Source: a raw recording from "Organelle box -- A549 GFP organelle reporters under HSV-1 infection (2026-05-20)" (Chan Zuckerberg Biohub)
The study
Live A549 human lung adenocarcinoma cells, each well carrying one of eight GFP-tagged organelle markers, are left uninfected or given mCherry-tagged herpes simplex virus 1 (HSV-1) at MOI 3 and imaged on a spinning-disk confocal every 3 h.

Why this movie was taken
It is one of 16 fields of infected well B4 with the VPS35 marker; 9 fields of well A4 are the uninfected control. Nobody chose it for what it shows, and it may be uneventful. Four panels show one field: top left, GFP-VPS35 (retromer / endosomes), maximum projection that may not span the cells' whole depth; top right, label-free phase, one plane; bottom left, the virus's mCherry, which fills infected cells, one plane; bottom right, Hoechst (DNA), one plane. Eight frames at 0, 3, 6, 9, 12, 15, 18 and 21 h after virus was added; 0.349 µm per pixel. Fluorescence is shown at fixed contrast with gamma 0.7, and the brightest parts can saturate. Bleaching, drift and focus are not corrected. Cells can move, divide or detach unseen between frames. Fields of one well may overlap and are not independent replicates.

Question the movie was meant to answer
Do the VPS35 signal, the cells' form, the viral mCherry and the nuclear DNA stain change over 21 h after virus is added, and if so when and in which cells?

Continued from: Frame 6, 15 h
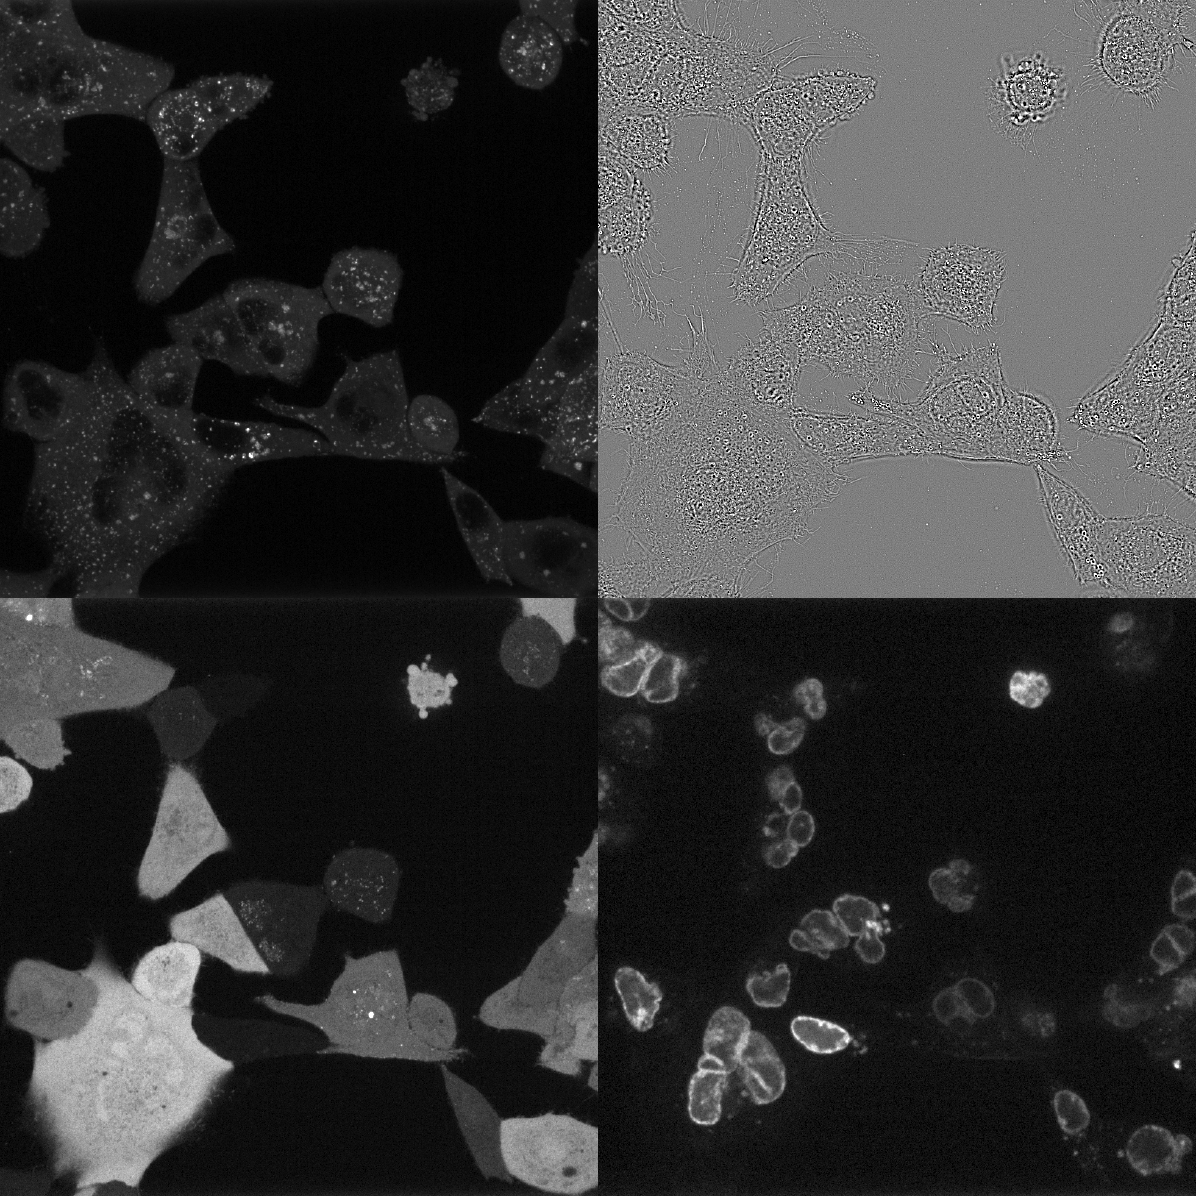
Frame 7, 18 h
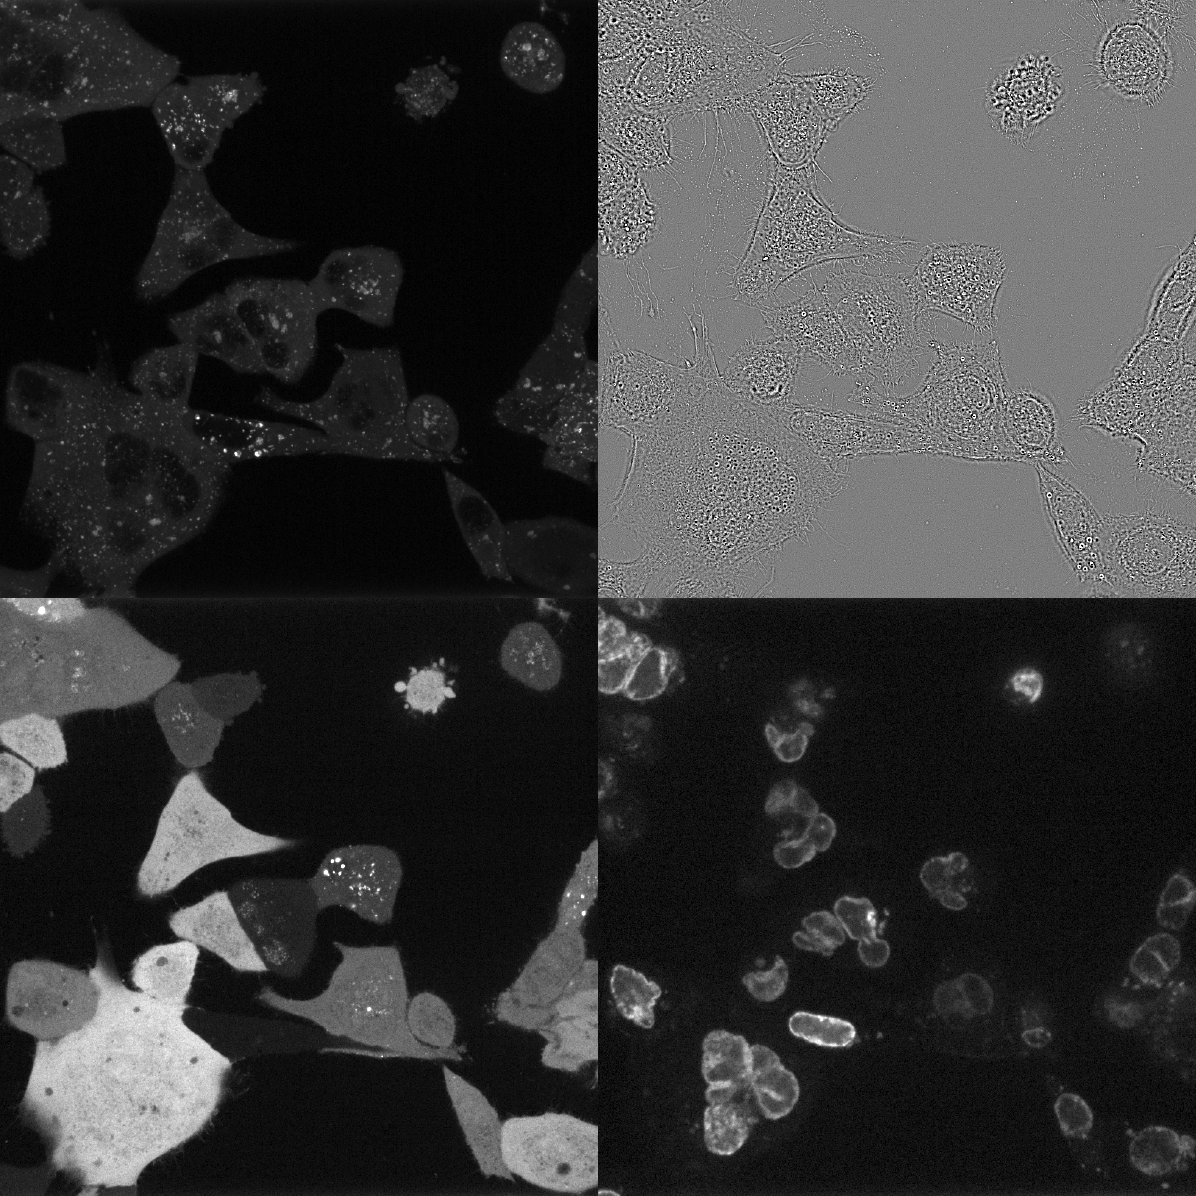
Viral gene expression keeps building in late starters, and mCherry is now gathering into discrete structures. In the square cell both the diffuse signal and the foci have risen sharply, while its VPS35 puncta have become fewer and confined mainly to one cluster. Its largest mCherry foci still lack equally bright VPS35 partners, so lysosomes or viral protein aggregates fit better than retromer-bearing endosomes. Perinuclear foci also become obvious in one cell of the brightening pair at the edge of the large island's remnant.

The multinucleate cell's cytoplasm has brightened to match its nuclei. Round mCherry-free spots, probably vacuoles or droplets, are now clearer, and its VPS35 puncta look sparser, although dimming across the field could reflect bleaching. The elongated cell keeps bright VPS35 puncta and a strong DNA rim, but its low mCherry has stopped rising.

The dying solitary cell's DNA has condensed further, yet it still retains mCherry. The small central cell's DNA has become crescent-shaped and its cytoplasm granular, perhaps early death. The spindle-derived cell has extended a process, so strong viral expression has not stopped it changing shape.

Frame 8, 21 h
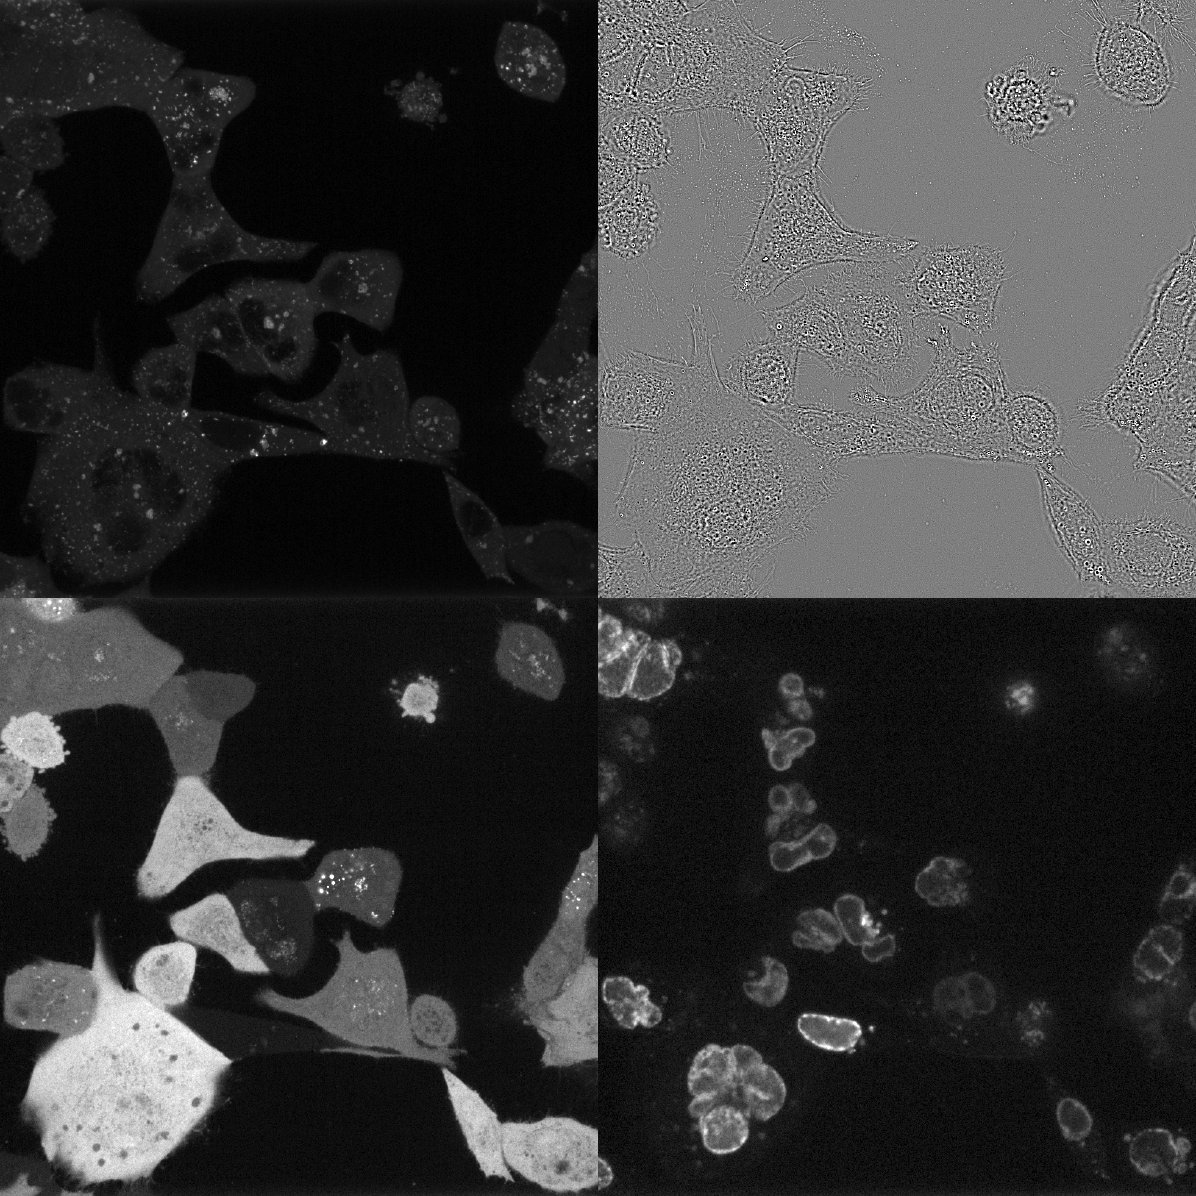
Late infection continues to damage cells, but unevenly. At the left edge, one bright cell that looked smooth at 18 h has drawn in and grown a blebbed border, its bright neighbour has gained mCherry-free spots, and a dimmer third cell has brightened while keeping the fringed border it already had. Similar beaded borders appeared on these and other cells hours earlier and settled in the square cell, so this may be renewed contraction and does not prove death. The small cell beside the triangular one has developed clearer mCherry-free spots and its DNA stays patchy, perhaps from vacuolation and nuclear breakdown.

Viral expression still rises in the lower-right pair, most steeply in its slender late starter, where mCherry has more than doubled. Foci emerge in the cell left of the multinucleate one, whose own vacuole-like spots multiply. The small central cell keeps its outline and mCherry, so the suspected death has not progressed clearly. The solitary cell's DNA has dimmed and broken up, yet mCherry remains.

The elongated cell stays faintly mCherry-positive at an unchanged level, with its DNA rim intact and its bright VPS35 puncta thinned. It is probably infected with little reporter. VPS35 puncta survive in most infected cells, so these frames show uneven endosome remodelling rather than wholesale retromer loss.

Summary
Retromer, reported by VPS35, cycles between the cytosol and endosomes to sort membrane cargo. HSV-1 uses the nucleus for its genome and, in other work, recycling endocytic membranes for its envelope (PMC8262985).

At 0 h the cells formed flat islands with many VPS35 puncta. By 3 h many had retracted, leaving fibres, before mCherry was detectable; cell-covered area fell from 63% of the field at 0 h to 39% at 9 h, then changed little. At 6 h viral expression appeared in a few cells, and the solitary cell's DNA had moved to a rim and bar. From 9 to 15 h expression spread and strengthened, and more nuclei gained DNA rims around dark interiors, probably replication compartments. A multinucleate cell brightened without visible internal boundaries, while sharp mCherry steps elsewhere showed that many touching cells remained separate.

The solitary cell shrank and blebbed by 15 h. Blebbed margins elsewhere came and went: the square cell's settled by 15 h, and one left-edge cell blebbed anew at 21 h. VPS35 puncta thinned mostly by 9 h but persisted in most infected cells.

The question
This movie, with the controls, answers largely. mCherry is undetectable at 0-3 h, appears in a few cells at 6 h and is widespread but uneven by 12-21 h. Form changes earlier, at 3 h, including in cells without detectable mCherry. Three uninfected fields instead spread, to about 90% cover by 21 h, while two other infected fields also shrank, so contraction belongs to the virus-treated well; one well per condition cannot fully exclude a well or inoculum effect. Overt death is clear only in the solitary cell, by 15 h. DNA rims appear at 6 h in the solitary and small central cells and are widespread by 12-15 h, including in cells with little mCherry; uninfected nuclei looked textured throughout. Overall Hoechst and diffuse VPS35 dimming occur in uninfected cells too and are probably mostly bleaching or dye loss. VPS35 puncta density, judged against the diffuse pool, falls by about 40% over 21 h but stays nearly constant without virus, so the thinning accompanies infection. Cell rounding may exaggerate it, and it does not prove retromer leaves endosomes.

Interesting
1. The elongated cell turns faintly mCherry-positive at 12 h and then plateaus at a few percent of the multinucleate cell's level, yet its DNA is strongly rimmed by 15 h. It is probably infected with little reporter, perhaps because late gene expression is limited. Confidence in infection is moderate; ICP4 and ICP8 staining with viral-DNA FISH would test it.

2. The multinucleate cell's nuclei form a tight cluster by 21 h within a continuous mCherry-filled cytoplasm. Shared cytoplasm is likely, but virus-driven fusion is uncertain because 3 h gaps hide its origin and multinucleate A549 cells exist in this well from the start. Imaging every few minutes with two differently labelled cell populations, with and without fusion-blocking antibodies, would test it.

3. mCherry foci become prominent in the late-starting square cell and the faint central cell, whereas the brightest multinucleate cell is mostly diffuse; but the early triangular cell has foci from 6 h, so late onset alone does not explain them. Foci coincide with VPS35 puncta little or no more than chance predicts, which favours lysosomes or protein aggregates over retromer endosomes. Their identity is unresolved; LAMP1 labelling, acidification inhibitors and correlative electron microscopy could distinguish lysosomes, aggregates and virions.

